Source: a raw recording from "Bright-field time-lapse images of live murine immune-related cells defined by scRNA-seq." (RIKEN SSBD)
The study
Single live mouse cells were filmed in bright field (Nikon Ti2-E, 20x objective), then isolated by an automated cell picker and profiled by single-cell RNA sequencing, which gave each cell its type. One set covers three cell lines; the other covers primary peripheral blood mononuclear cells (CD4+ T, CD8+ T and B cells).

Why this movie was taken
It is one of many recordings in a collection pairing live images with sequencing-defined cell type, and was not chosen for any event. It shows one primary cell typed as CD4+ T. There is no fluorescent marker: grey levels are optical contrast and depend on focus. Single panel, one focal plane, 30 frames 1 min apart (0 to 29 min). The field is a 32 x 32 µm crop, enlarged 4x (bicubic) from 0.32 to 0.08 µm per pixel, so fine detail is limited; contrast is fixed and no frames were dropped or averaged. The crop appears re-centred on the cell in each frame (inferred), so travel across the dish cannot be read. Any other cell in view is of unknown type. No treatment, stimulus or control is recorded; strain, medium, temperature and substrate are not given.

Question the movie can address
What do the cell's outline, size, internal texture and surroundings look like over 29 min, and do they change?

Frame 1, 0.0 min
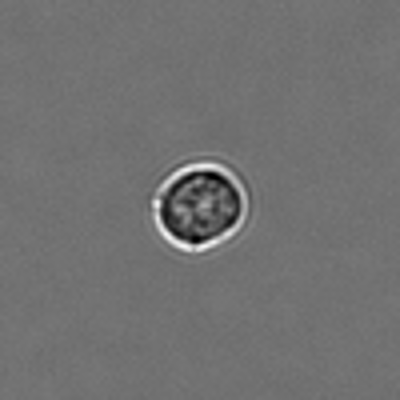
This is a single primary mouse CD4+ T cell, a helper lymphocyte that circulates until its T cell receptor meets peptide on MHC class II. In resting T cells generally, a nucleus with clumped heterochromatin fills most of the volume, leaving a thin shell of cytoplasm with a few mitochondria. Cortical actin, tied to the membrane by ERM proteins, keeps the cell round and carries short microvilli. Chemokine or antigen signals loosen that cortex, so the cell polarises with a leading edge and a uropod; activation enlarges it over many hours. With no stimulus recorded, the movie probes baseline behaviour: whether shape, size and texture hold over 29 min.

At the start the cell looks quiescent and intact. It is about 6–7 µm across, as expected for an unactivated lymphocyte, and its continuous, sharply refracting edge argues against lysis or blebbing. It is slightly angular rather than perfectly round, with no lamellipodium or uropod. The mottled interior probably reflects chromatin clumps overlaid by organelles, which bright field cannot separate. Two local features sit at the edge: a small bright spot on one flank, perhaps a tiny protrusion or attached particle, and a dense dot beneath a slight corner, perhaps a granule or membrane fold. No neighbour touches the cell, so contact signalling is not evident.

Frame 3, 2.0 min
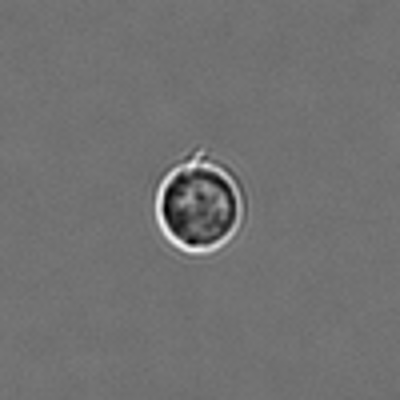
The T cell now carries a thin, slightly forked-looking surface projection reaching roughly 1 µm beyond its rim, while its body has become rounder. This strengthens the idea that the earlier bright flank spot was a small protrusion: at 1 min that flank showed a faint, fuzzy outgrowth, and by 2 min a sharper one stands about a quarter turn around the edge. The cell may have turned, carrying one structure round and into focus. The interior mottling matches best, though weakly, if it turned the same way by about 60°, which leans towards a single structure on a turning cell. A dense edge dot lies at about the same position at 0 and 2 min but is indistinct at 1 min, so it may not be one fixed mark, and a second projection remains possible.

Bundled actin beneath the membrane could build such a finger at about this speed; a membrane tether or attached debris would look similar. The smoother outline probably reflects more even cortical tension, or a different viewing angle. Size is about unchanged, and one narrow projection without a broad leading edge does not amount to polarisation.

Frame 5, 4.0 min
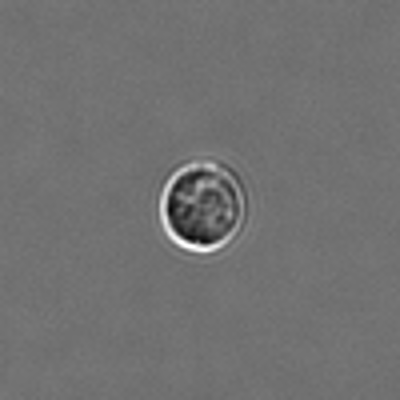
The T cell's finger-like projection has gone from its profile within a minute. At 3 min the rim is instead broken into a short separate segment, about an eighth of a turn along from the finger's base. By 4 min the rim is nearly continuous, with only a slight brightening close to the old site and a faint, thin stretch along the neighbouring flank. The finger may have been withdrawn as its actin core disassembled. In lymphocytes generally, blocking actin assembly removes most microvilli within 1 min (PMC7516127), so this speed is plausible. It may also have folded flat against the surface, or been carried above or below the focal plane as the cell rolled.

The interior favours some rolling: its mottling is redrawn each minute, and a pale arc now curves around a rounder, darker zone. Chromatin in resting lymphocytes generally does not reorganise that fast, so the nucleus is probably turning, with or without the whole cell, though a focus shift would add to this. The cell measures about 0.2 µm smaller at 4 min, but its rim is also dimmer, so focus explains this better than volume loss. The cell remains unpolarised.

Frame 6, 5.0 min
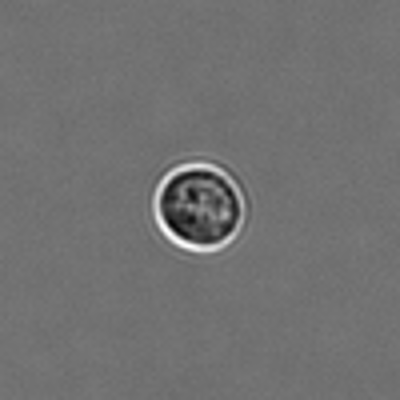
The T cell's surface is now smooth all the way round: the leftover brightening near the finger's old site has gone, and the rim there is continuous. This fits a finger that was fully withdrawn or folded flat, with cortical tension evening out the membrane, although the structure could still lie above or below the focal plane. The body has relaxed from a slightly upright oval into a blunt one with a tilted long axis. It is a few tenths of a micrometre wider, too little to call growth when the rim's apparent thickness varies with focus.

Inside, a pale arc, a bright spot and a pale streak are again visible, with a dark clump sharpened beside the streak, but the pattern does not line up with the previous one in place. It matches better, though only slightly above chance, if the interior turned by about 40° in the focal plane. The nucleus or whole cell has therefore probably turned, with focus adding to the change. The cell remains intact and unpolarised.

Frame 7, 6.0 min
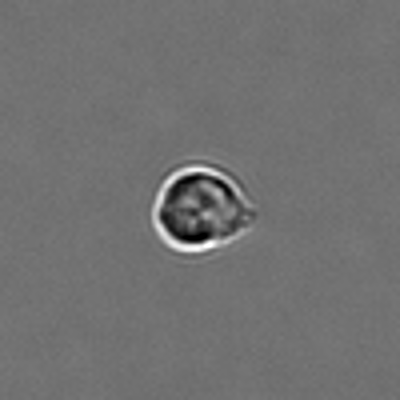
The T cell has drawn its whole body out of round, pushing or pulling one flank into a blunt, tapered tip about 1 µm beyond its former outline in under a minute. Unlike the earlier finger, this broad-based extension pulls the adjoining sides of the body into a teardrop, so cortex and cytoplasm are both being displaced. The rim's contrast fades along the tip, suggesting a thinner region, and a small bright spot within it may be a vesicle or membrane fold. The dense, mottled mass, probably mainly nucleus, stays in the rounded part.

Local cortical weakening with actin assembly could produce a leading protrusion this fast; myosin-driven contraction could instead form a uropod-like tail. Re-centring hides travel, so front and rear cannot be assigned. A local adhesion holding the membrane, or an existing extension rolling into view, is also possible. The body is slightly narrower across, favouring redistribution over growth, and its edge shows no sign of rupture.

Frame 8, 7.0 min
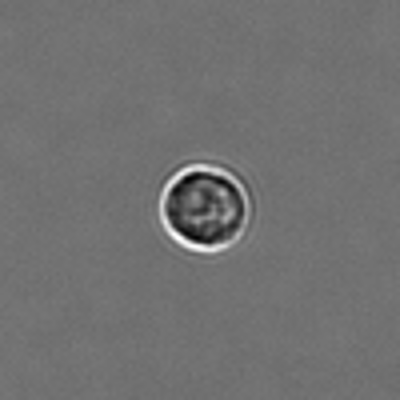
The T cell has undone its teardrop within a minute: the tapered tip is gone and a continuous rim closes the flank where it stood, leaving a nearly circular body about 7 µm across. The long axis has shortened by roughly 1 µm while the width is slightly greater, as expected if cytoplasm from the tip flowed back into the body. Actin disassembly in the tip, with cortical tension pulling the surface round, could do this in under a minute; naive human T cells carry a cortical tension of about 150 pN/µm (PMC10225623). Release of a local adhesion would let the cell recoil similarly.

The interior mottling largely keeps its pattern and orientation across this minute, although a dark curved band around a paler patch now stands out. The cell and nucleus therefore did not roll much, and the tip was probably truly retracted rather than carried out of focus. So brief a shape counts against a stable uropod or established polarity; a short-lived probing protrusion now seems likelier. No fragment was left behind, and the edge looks intact.

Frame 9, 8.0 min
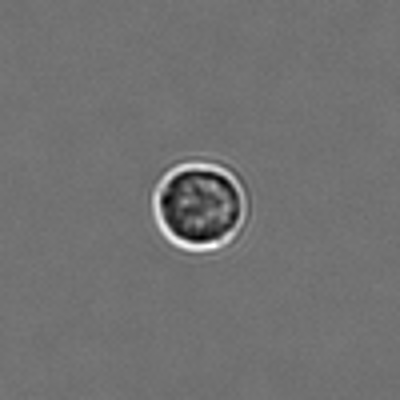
The T cell stays rounded for a second minute after losing its teardrop, and its outline evens out further, so cortical tension probably still dominates and no new leading edge or tail has formed. This supports the view that the tapered tip was a short-lived deformation. The bright rim is slightly thicker while the dark body within it keeps the same width, so the small gain in overall diameter is better explained by focus than by swelling.

The interior is still recognisably the same pattern, turned by roughly 15–20° in the focal plane, so the nucleus or whole cell rotated modestly without rolling over. The dark curved band has broken up in the process, while a pale arc along the opposite flank persists. A dense spot now stands out just beneath the membrane on one flank. It could be a granule, a mitochondrial cluster or peripheral chromatin brought into focus, and I cannot link it to the edge dot seen at the start. One small irregularity in the rim is too slight to call a protrusion.

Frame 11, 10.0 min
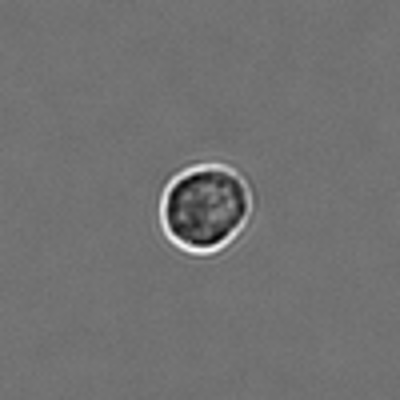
The T cell's rounded state lasts only a little longer: one flank is locally disturbed at 9 min, and by 10 min the body has become a blunt, slightly angular oval. At 9 min the bright rim fades along that flank and ends at a small bright spot, which could be a short protrusion, a membrane fold or an attached particle. A minute later the spot is gone, the rim is continuous though still thin there, and the neighbouring edge has flattened.

Uneven cortical tension, with actin turning over locally and myosin pulling on the rest, could produce this. A rolling cell showing a different profile would look similar. The disturbance followed by a closed rim favours a fold or thin extension over rupture, and overall size is about unchanged.

The dense spot beneath the opposite membrane persists at 9 min but is not distinct at 10 min, when interior contrast also softens, so tilt or focus may explain its loss. No stable front or tail has formed.

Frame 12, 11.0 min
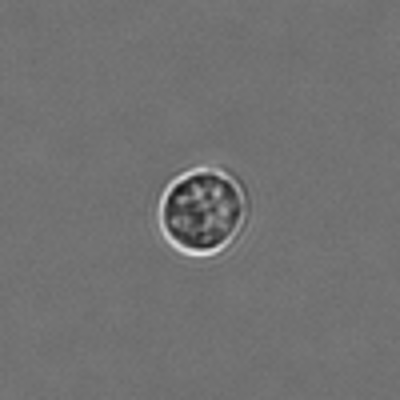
The T cell has drawn back from its blunt oval towards a rounder outline, so the angular shape lasted no longer than the earlier deformations. The corner on the far flank has softened, though the neighbouring flattened edge is still partly there. Cortical tension evening out after a local disturbance would do this, as would a slight roll. The cell measures a few tenths of a micrometre narrower, but its rim is also thinner and dimmer, so focus explains this better than volume loss.

The interior now shows pale patches separated by dark clumps and strands. Mouse lymphocyte nuclei generally have dense heterochromatin clusters, and a focal plane passing through them could give this pattern, with organelles adding to it. Since the rim changed too, a focus or height shift is likelier than chromatin remodelling within a minute. A small notch at one pole, with faint haze beyond it, could be a fold or an out-of-focus projection, but it is too weak to call. The cell remains intact and unpolarised.

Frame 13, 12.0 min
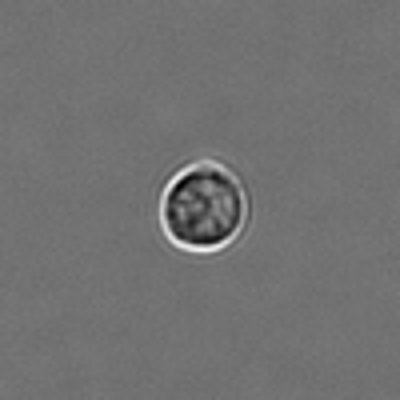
The T cell is pushing or drawing out a small, broad-based peak at the pole where I saw a notch and haze a minute ago, so that irregularity was probably the start or an out-of-focus view of this structure. The peak stands roughly half a micrometre above the rounded contour, smaller than the teardrop tip at 6 min. The dark, mottled body keeps about the same height and does not enter it, leaving a paler gap under the rim. That gap is probably thin cytoplasm, with the stiffer nucleus staying behind.

Local actin assembly, or membrane held by an adhesion, would suit the pointed shape. A pressure-driven bleb usually looks rounder, but cannot be excluded, and neither can a roll exposing an existing ridge. The formerly flattened flank has rounded out, so tension has shifted around the cortex. Dark strands inside are redrawn into a hook around a pale patch, again consistent with tilt or focus. One minute of peak is not yet polarity.

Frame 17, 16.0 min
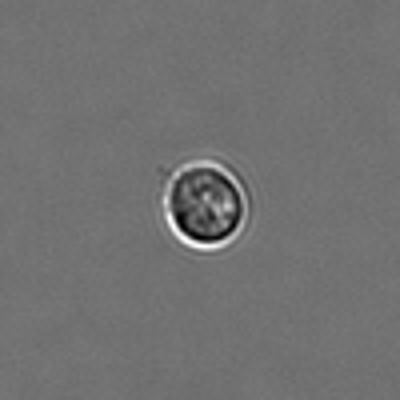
The T cell has taken back its peak and rounded up again, then begun to disturb a different stretch of its surface, so no lasting front or tail came of it. At 13 min the peak has shrunk to a blunt corner slightly further round the edge, where the rim breaks into small bright spots, probably folded membrane or the remnant of the projection. By 14 min the cell is almost circular with a continuous rim, as expected if local actin disassembled and cortical tension evened out. The interior pattern survives this last step, turned by about 25° in the focal plane. The nucleus or cell therefore rotated without rolling over, and the corner was probably smoothed away rather than carried out of focus.

The cell then narrows into a slightly tilted oval. By 16 min one flank has a thin, beaded rim with a faint speck about 1 µm outside it, perhaps an out-of-focus finger, or debris. A bright spot near the opposite flank holds its place from 15 to 16 min, which hints that the cell did not roll far in that minute, although the rest of the pattern changes. Size shows no sustained change.

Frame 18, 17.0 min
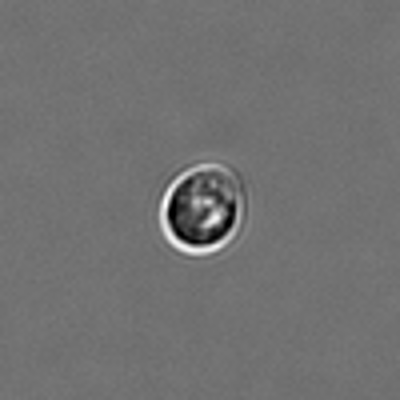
The T cell has shifted its asymmetry to another part of its surface: the oval's long axis has swung by about 50°, and one end tapers bluntly, about a quarter turn from the flank that was beaded. Beneath this end the interior is paler, the dark inner border is interrupted and the rim is thin. Cytoplasm has probably collected there while the denser nuclear mass stays in the broader part, as would suit a shallow, broad protrusion; a tilted cell with that end out of focus would look similar.

The formerly beaded flank is smooth and the outlying speck is gone, so a finger may have been retracted or debris may have drifted off. Inside, a bright oblique streak and a short central bar replace the earlier spots. The pattern matches best, near chance level, if turned by about 40° in the same sense as the long axis, so part of the change may be the whole cell turning rather than a new asymmetry, with focus adding unusually strong contrast. Chromatin remodelling within a minute is less likely. The dark body measures about 0.2 µm smaller, within what focus can produce, and one minute of taper does not establish polarity.

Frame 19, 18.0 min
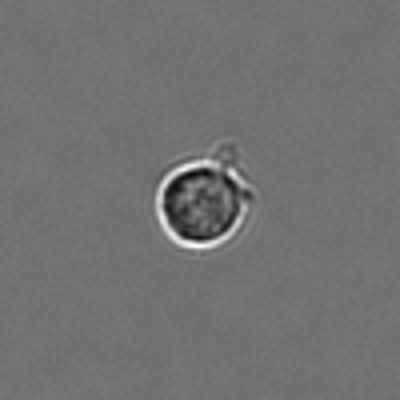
The T cell now carries two separate surface projections on the side that was tapering a minute ago, while its body has rounded up. The larger is a pale, thin lobe about 1.5–2 µm long and wide. The bright rim is interrupted at its base, suggesting continuity with the cytoplasm. About 2.5 µm along a flattened stretch of edge sits a small dense knob, perhaps a short finger seen partly end-on.

This supports my reading of the taper as a shallow protrusion, possibly one that was mostly out of focus. Branched actin assembly could spread a thin lobe this quickly; a pressure-driven bleb could too, though its irregular outline fits that less well. Attached debris or an existing structure rolled into view remains possible.

The bright streak and bar inside are gone and the mottling is finer and lower in contrast, so the nucleus probably turned or the focus shifted. The rest of the rim is intact. The activity on one side is a candidate front, but not yet lasting polarity.

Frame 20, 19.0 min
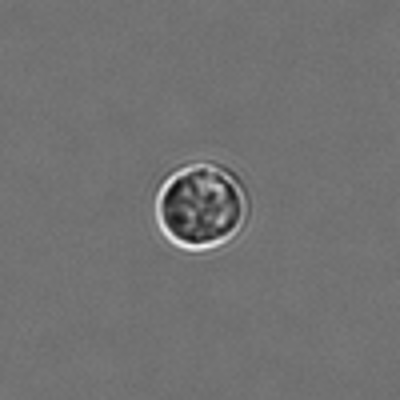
The T cell has lost both projections within a minute, so the side I called a candidate front did not develop into lasting polarity. A continuous rim now closes the former base of the lobe and the site of the knob, and the flattened edge between them has rounded out. Rapid actin disassembly with cortical tension drawing membrane back could do this. The lobe and knob could also have rolled above or below the focal plane, or, if they were attached debris, come away. No fragment is visible nearby, and overall size is unchanged.

A slight corner with a dense dot beneath it remains near the lobe's old base, perhaps a membrane fold left by retraction, though I cannot trace it directly. The interior has gone from fine mottling to coarse, contrasting clumps and pale patches, including a dark clump on the opposite flank. With the rim also thinner on the formerly active side, a tilt or focus shift is likelier than chromatin remodelling, and favours caution about true retraction.

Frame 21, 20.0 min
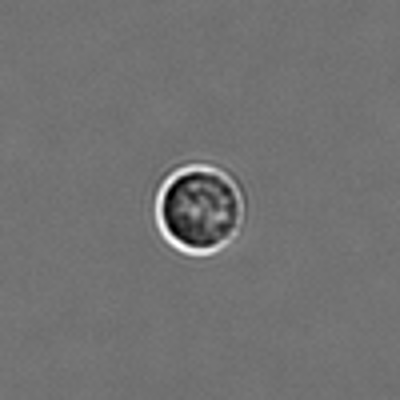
The T cell has rounded up further, becoming almost circular. The corner left near the lobe's old base is gone, along with the dense dot beneath it, which suits my guess of a membrane fold that cortical tension then flattened, though a roll could also have hidden it. This is the second minute without a projection on the formerly active side, consistent with that activity having been transient. The rim is thicker and brighter while the dark body, now rounder, keeps the same average width, so focus or cell height probably changed, and overall size is essentially the same.

On a flank roughly a third of the way round from the lost corner, the rim thins and carries a small bright irregularity, perhaps a fold or the start of a short projection, but too slight to call. Inside, the dark clump opposite has dispersed or left focus and a dark arch has appeared, while a pale patch near that thinned flank may persist, so a modest tilt plus focus would suffice. The cell remains intact and unpolarised.

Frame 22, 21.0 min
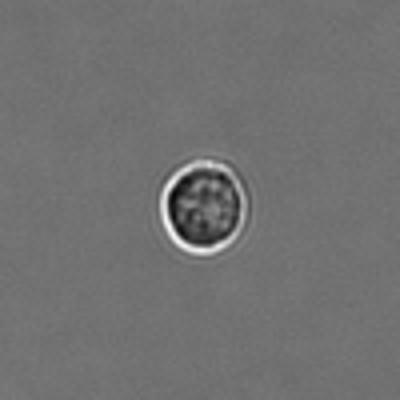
The T cell has eased from nearly circular into a slightly angular oval, lengthening by about 0.3 µm along one axis while its width barely changes. At one end the contour has a low shoulder, and the adjoining flank is flatter. A small bright spot sits in the rim there, probably a membrane fold or a short projection seen end-on. Slightly uneven cortical tension or a modest roll would suit so small a change, and growth is not needed to explain it.

The thinned flank's irregularity from a minute ago has gone and the rim there is continuous, so it did not grow into a projection at that site. The new spot lies about a third of a turn away; whether the same structure was carried round cannot be told. Inside, the dark arch has given way to smaller clumps and a pale streak near the opposite flank, again favouring nuclear or whole-cell tilt, with focus contributing, over chromatin remodelling. The cell remains intact and unpolarised.

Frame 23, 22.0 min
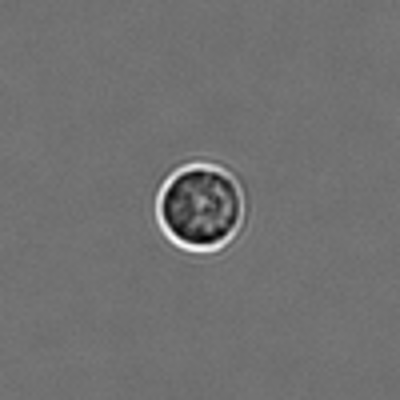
The T cell has undone its slight oval within a minute and is again almost circular. Its long axis has shortened by about 0.4 µm while its width has grown only slightly, as expected if cortical tension evened out and redistributed the contents without volume loss. A slight roll, showing a rounder profile, would look similar.

The low shoulder has gone, as has the bright spot in the rim there, so that spot did not grow into a projection. It was probably a membrane fold smoothed away or carried out of focus. The edge is continuous apart from a small, blunt corner near the opposite end, too slight to call a new protrusion.

Inside, the pale streak is lost, and a central bright spot, a dark hook beside it and a pale arc along the flank opposite the old streak appear instead. This again suggests the nucleus or whole cell tilted, with focus contributing. The cell remains intact and unpolarised.

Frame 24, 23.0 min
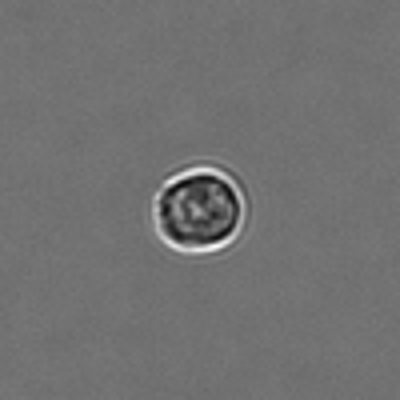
The T cell has broken its roundness again, flattening one flank and bulging slightly at the neighbouring end, where the rim turns thin and beaded. A small step separates the two, as if a shallow ruffle or row of short projections were emerging beside a tauter stretch of cortex. Local actin assembly there, with myosin tension flattening the adjacent edge, could do this within a minute; folded membrane or a roll exposing existing projections would look similar. The cell lengthens toward this end by about 0.4 µm and shortens across by about 0.2 µm, so its contents were probably redistributed rather than increased.

The beading resembles that at 16 min, but I cannot tell whether the same membrane is involved. The previous blunt corner has smoothed away without growing. Inside, the central bright spot seems to persist as an oblique streak, while new dark clumps appear around it and beneath the beaded rim, suggesting modest tilt plus focus. The cell looks intact, and one minute of asymmetry is not polarity.

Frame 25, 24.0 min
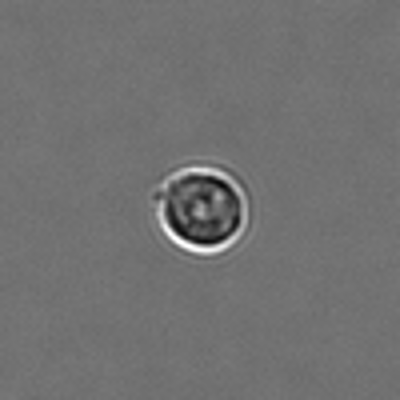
The T cell has gathered its surface activity into one small, dense knob while the rest of its body rounds up. The knob stands roughly half to one micrometre beyond the edge, close to the step where the flattened flank met the beaded rim a minute ago. The beading has largely smoothed out and the flank has rounded. One of the short projections I suspected may have lengthened by local actin assembly, or the shallow ruffle may have collapsed into a fold as cortical tension evened out. An adherent particle would look similar.

Beneath the knob the rim is thin and partly interrupted, and a grey patch breaks the dark inner border, suggesting but not proving continuity with the cytoplasm. The knob resembles the one at 18 min, though identity cannot be traced.

The interior is still recognisable from a minute ago, with its central bright spot and ring of darker clumps in place or turned by no more than about 25°. A large roll is therefore unlikely, and the knob probably arose from the disturbed stretch of cortex rather than turning into view from elsewhere. Overall size is about unchanged, and the cell remains unpolarised.

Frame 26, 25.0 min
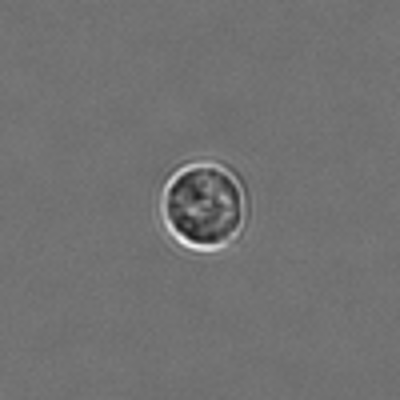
The T cell has lost its knob within a minute, and a smooth, continuous rim now closes the flank where it stood, with no fragment nearby. As with the earlier projections, actin disassembly and cortical tension could have drawn it back or flattened it. A roll could have hidden it, or a loosely attached particle could have come away, so the suspected continuity with the cytoplasm remains unproven.

The flank facing away from the old knob has flattened slightly. Next to that flatter stretch the rim thins to a small notch with faint haze beyond, perhaps a fold or an out-of-focus projection, but too weak to call.

Inside, finer clumps, pale patches and a small ring-like spot replace the simpler pattern. A bright spot near the flattened flank may persist, but the pattern as a whole no longer matches the previous one, so how far the nucleus or cell turned cannot be judged. The rim and dark inner border are also thinner and fainter, so focus probably explains much of the new texture. The long axis shortens by about 0.3 µm while the average diameter changes by less than 0.2 µm, which is rounding more than shrinkage. The cell remains intact and unpolarised.

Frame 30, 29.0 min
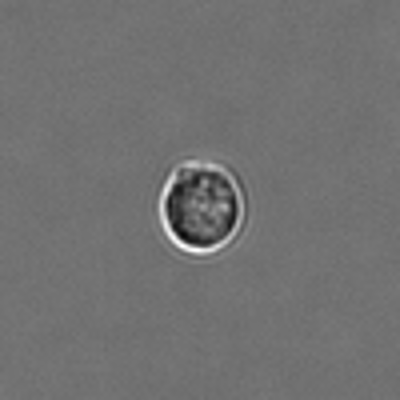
The T cell keeps moving its surface activity from site to site, and the recording ends with a new shoulder rather than an established front or tail. The notch seen at 25 min closes. At 26 min the rim opens about a quarter turn away over a pale, spotted zone, perhaps a shallow ruffle seen partly from above, and by 27 min the cell is round and sealed again.

At 28 min it appears as a low oval with a faint rim and a strong streak inside, so focus or a tilt probably explains much of that view. A minute later it is about 0.9 µm taller, with a beaded shoulder over a pale patch that interrupts the dark inner border. Local actin assembly could push thin cytoplasm out there while the nucleus stays behind; folded membrane or a roll would look similar.

Over 29 min, size shows no sustained change and the edge never clearly ruptures. This suggests a live, unpolarised lymphocyte with a restless cortex, although bright field cannot establish activation state.

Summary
A circulating CD4+ T cell probably keeps its round shape by balancing cortical tension from actin, myosin and ERM-linked membrane against local actin assembly. In resting leukocytes generally, much of the ERM pool is already active and holds the membrane to the cortex (PMC7073024). The nucleus fills most of a resting lymphocyte, so small cytoplasmic protrusions can form around a stiffer core.

This cell starts slightly angular at about 6–7 µm, with a bright spot on one flank. It shows a thin projection at 2 min, gone from the profile by 4 min, then a teardrop tip at 6 min that is gone by 7 min. A small peak at 12 min gives way to a nearly circular outline by 14 min. Later come a beaded flank (16 min), a lobe with a knob (18 min), a single knob (24 min) and a beaded shoulder over pale, probably nucleus-free cytoplasm (29 min). The cell rounds up between most episodes and never keeps a front or tail. Cortical actin turnover is the likeliest cause. Rolling is unlikely to explain the loss of the teardrop or of the 13 min corner, because the interior pattern survives both steps, but rolling, focus or attached particles could explain other episodes.

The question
The movie answers this partly. The outline clearly changes: the cell is angular at 0 min, smooth and nearly circular at 7 min, a tilted oval at 16 min, slightly lengthened at 21 min and shouldered at 29 min. Size shows no sustained change: the mean rim diameter stays between about 6.3 and 6.8 µm, and the smallest values come with a faint or broken rim. The mottled interior does not match from one minute to the next in most intervals, but in a few it is recognisable, in place (6–7 min) or turned by roughly 15–25° (7–8 and 13–14 min). One focal plane cannot say whether the nucleus or the whole cell turned, or separate out-of-plane rolling, focus and true reorganisation elsewhere. The surroundings stay empty apart from occasional specks or haze near the edge, such as at 16 min, and no neighbour makes contact. Migration, activation state and the cause of the changes cannot be read.

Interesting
1. The cell forms repeated protrusions, most seen in a single frame, so they live less than about two minutes, without polarising. Another CD4+ T cell in the same collection does elongate, with a narrow tail and a broad opposite end, while a B cell makes a similar one-frame teardrop, so this restlessness is neither the limit of what CD4+ T cells do here nor peculiar to them. It could be spontaneous probing, or a response to handling or weak adhesion. I am fairly confident that the outline changes, and only moderately that actin drives it. Film LifeAct-labelled cells every few seconds, with and without latrunculin, an Arp2/3 inhibitor or a formin inhibitor, on adhesive and non-adhesive surfaces.

2. The interior turns in the focal plane in some minutes, most clearly by about 25° between 13 and 14 min, while size holds. The nucleus or whole cell may be turning, perhaps through microtubule and actomyosin forces or passive rolling. I am fairly confident of that turn and of the one between 7 and 8 min, but not of its cause, and elsewhere focus may dominate. Film faster, take z-stacks with a DNA dye and a membrane marker, then compare cells given nocodazole or blebbistatin.

3. Irregularities appear at many places around the edge, yet the strongest one in a frame never falls in the quarter where the rim is thickest and brightest. A hidden axis, perhaps set by the centrosome, could keep one side of the cortex quiet. My confidence is very low: the rim is also dimmest on the same side in a B cell from the collection, which points to uneven illumination making edge structures easier to see on some sides, and the cell's turning prevents tracing the same membrane. Map many cells with a centrosome marker and rotate the dish.

